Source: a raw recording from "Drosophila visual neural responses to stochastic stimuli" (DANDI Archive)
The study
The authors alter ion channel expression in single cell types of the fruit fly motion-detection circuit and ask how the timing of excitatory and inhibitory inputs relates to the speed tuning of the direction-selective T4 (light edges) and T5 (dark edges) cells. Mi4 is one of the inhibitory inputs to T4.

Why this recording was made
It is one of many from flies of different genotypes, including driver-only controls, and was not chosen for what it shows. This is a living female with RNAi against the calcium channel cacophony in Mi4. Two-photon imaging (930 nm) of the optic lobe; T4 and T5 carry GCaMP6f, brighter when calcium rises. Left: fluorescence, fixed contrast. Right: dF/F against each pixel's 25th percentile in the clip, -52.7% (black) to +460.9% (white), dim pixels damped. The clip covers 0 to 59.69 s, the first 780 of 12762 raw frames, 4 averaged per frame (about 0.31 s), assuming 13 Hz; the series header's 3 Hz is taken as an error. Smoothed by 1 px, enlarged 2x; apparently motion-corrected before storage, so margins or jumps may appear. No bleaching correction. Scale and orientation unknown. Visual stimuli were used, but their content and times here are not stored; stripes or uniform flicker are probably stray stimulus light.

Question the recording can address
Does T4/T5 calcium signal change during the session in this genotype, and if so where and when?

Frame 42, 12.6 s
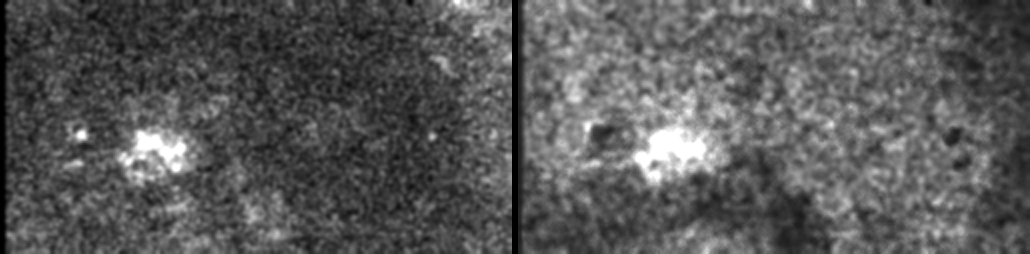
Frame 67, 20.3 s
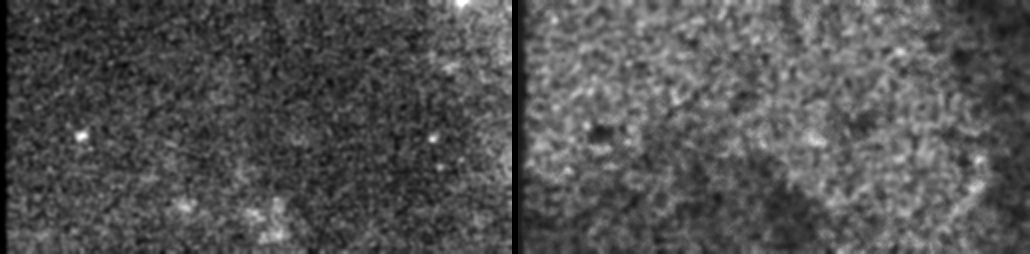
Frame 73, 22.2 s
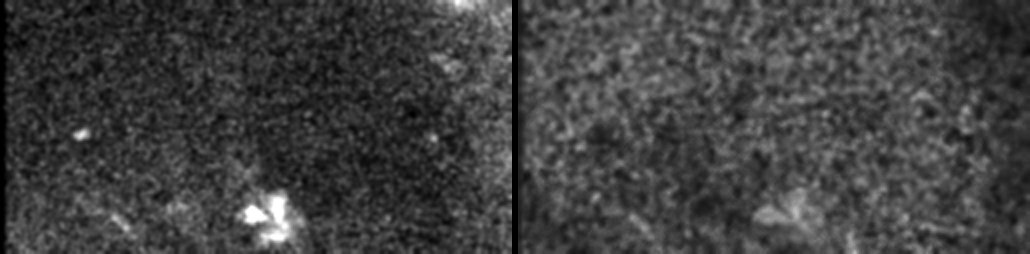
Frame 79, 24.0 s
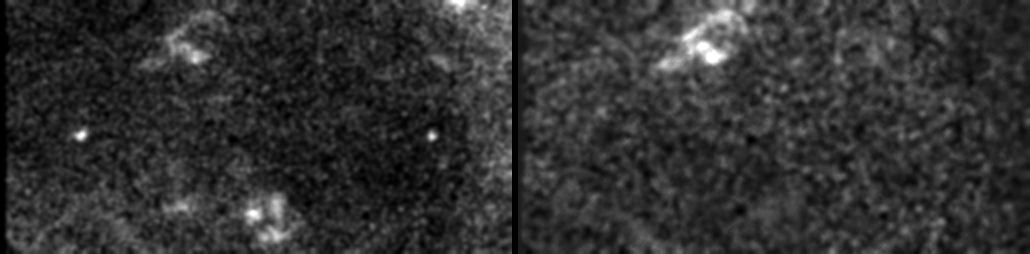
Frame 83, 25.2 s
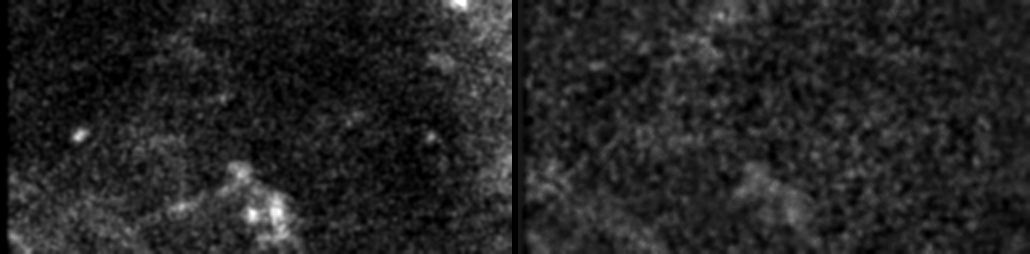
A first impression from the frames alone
Two neighbouring sites show reciprocal preference for cycle one and cycle two. Seen: the focus near the compact spot reaches about seven times rest in cycle one but only about a fifth of that strength in cycle two. The focus farther out is strong in cycle two and nearly absent in cycle one. Established: T4 and T5 with one preferred direction share a lobula plate layer. Inference: the pair may be opponent-direction processes lying side by side. The outer site's response to both rising and falling light would fit mixed T4 and T5 terminals of one direction. The 34.5 s focus is a branched blob whereas the 47.4 s remnant is an oblique two-lobed shape, so different cells in one place may serve each polarity.

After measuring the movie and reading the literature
Neighbouring bands prefer different sweeps, as known layers
In one fly, two neighbouring strips of motion-detection cells answered one each of two successive stimulus cycles; the travel of the response suggests that the stimulus moved in opposite directions, which the known layering of this brain region would explain, though the stimulus itself is not recorded.

What this clip cannot show comes first. The stimulus direction is not stored, each direction is presented at most once, and T4 and T5 share one label. Direction selectivity, layer identity and cell type are therefore inferred.

The first reader's observation holds in 2 of 2 sites and 4 of 4 events. The inner site answers the first brightening strongly (+282) and the second weakly (+42); the outer site does the reverse (+35, then +266) and answers the second darkening (+134) but barely the first (+12). Subtracting a local surround leaves this unchanged. Because those masks were picked at the peaks, I also counted whole bands: the left favours cycle one and the right favours cycle two for both polarities, though neither is silent in the other cycle. Re-registration changes nothing, and the tissue shifts far less than the distance between the bands.

The foci are moments of a travelling response. During brightening, activity moves down the picture in cycle one and up in cycle two; in the second darkening it moves up. The first darkening shows no significant travel, so an earlier statement that it sweeps down is withdrawn.

The likeliest explanation is that edges swept in opposite directions and adjacent lobula plate layers, each receiving T4 and T5 terminals of one direction, answered in turn. Reversal of the brightening response is seen in 4 of 6 movies including this one: both a second Mi4 knock-down fly and an Mi1 driver control show it, as does an Mi1 slowpoke fly. One knock-down movie with much missing area travels the same way twice, and the Mi4 driver control is undecided. Reversal for darkening is robust only in the Mi1 control. Since that control shows the pattern, Mi4 knock-down is not needed for it; whether it alters it is untested.

Agreement between brightening and darkening preference beats a shifted-map null in the band region (sign 94%, p=0.015), a region drawn after seeing the map; over the whole field it does not (73%, p=0.20). Stray light does not give an independent reading of direction.

The arrangement is textbook: adjacent layers represent opposite directions (PMC7069908), T4 and T5 of one direction share a layer (PMC5582866), and terminals imaged in the lobula plate show direction-specific sublayers (PMC5047565). The source paper could not be read. The differing shapes for light and dark may reflect separate T4 and T5 terminals, or a moving response sampled every 0.31 s; the movie cannot decide. The finding is sound but ordinary.

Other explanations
1) Chance cycle-to-cycle variation or adaptation at two sites: against, both polarities follow the same preference and the arrangement recurs in other flies; not excluded within this fly because n=1 per cycle; about 0.06. 2) Sweeps differing in axis, position or speed rather than being opposite: the stimulus is unknown, but ON travel reverses along nearly the same axis; about 0.07. 3) Drift or motion-correction jump: registration leaves the result unchanged in this movie (median shift 0.5, maximum 2.8 half-px), far below the 20-38 half-px band offset; under 0.01. 4) Stray light: broad and slow, while foci are local, peak for 1-3 frames and survive local-surround subtraction; under 0.01. Partial ON/OFF mismatch within a band: separate T4 and T5 terminals, or a moving response sampled at different moments; not separable here.

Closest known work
Nearest: PMC7069908 (passages opened), which states that adjacent lobula plate layers represent opposite directions of motion, with T4/T5 terminals in them and LPi cells between. Same: neighbouring opposite-preference bands. Differs: a review, no such raw sweep in Mi4-Cac flies. PMC5582866 (passages opened): T4 and T5 subtypes of one direction project to the same one of four layers (citing Maisak et al. 2013, not opened); differs in genotype and aim. PMC5047565 (passages opened): calcium imaging of T4/T5 terminals shows cardinal directions activating specific sublayers; differs in using gratings and GCaMP5. PMC13211874 (passages opened): C2/C3 feedback and T4/T5 selectivity, not this pattern. Left as new: only one more example, in this genotype.

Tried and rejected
Whole-field ON/OFF agreement in this movie failed (rho 0.08, p=0.43; 0.19, p=0.38); the band box was drawn after seeing the map, so its p values are optimistic. Whole-field pixel travel did not show reversal here either (t-y: ON1 0.52, ON2 0.37, OFF1 -0.34, OFF2 0.19), because the lower patches respond in both cycles. The earlier claim that OFF1 sweeps down the left band is withdrawn. Band offset has the opposite sign for ON and OFF in 15982675 (-58, +45) and is inconsistent in 15982339 and 15982677 (55-59% of rows for ON). Re-registration was run on all six movies and did not rescue the undecided two. Stray-light reversal is not a usable direction readout. Could averaging or excerpting create it? Averaging 4 raw frames (0.31 s) turns a moving response into static-looking foci and can make ON and OFF masks differ, but cannot create opposite preferences about 25 s apart. The 60 s excerpt, of a recording about 16 times longer, is why each direction appears once. A single optical plane hides where layers lie in depth. The fixed contrast clips the brightest pixels and so understates peaks.

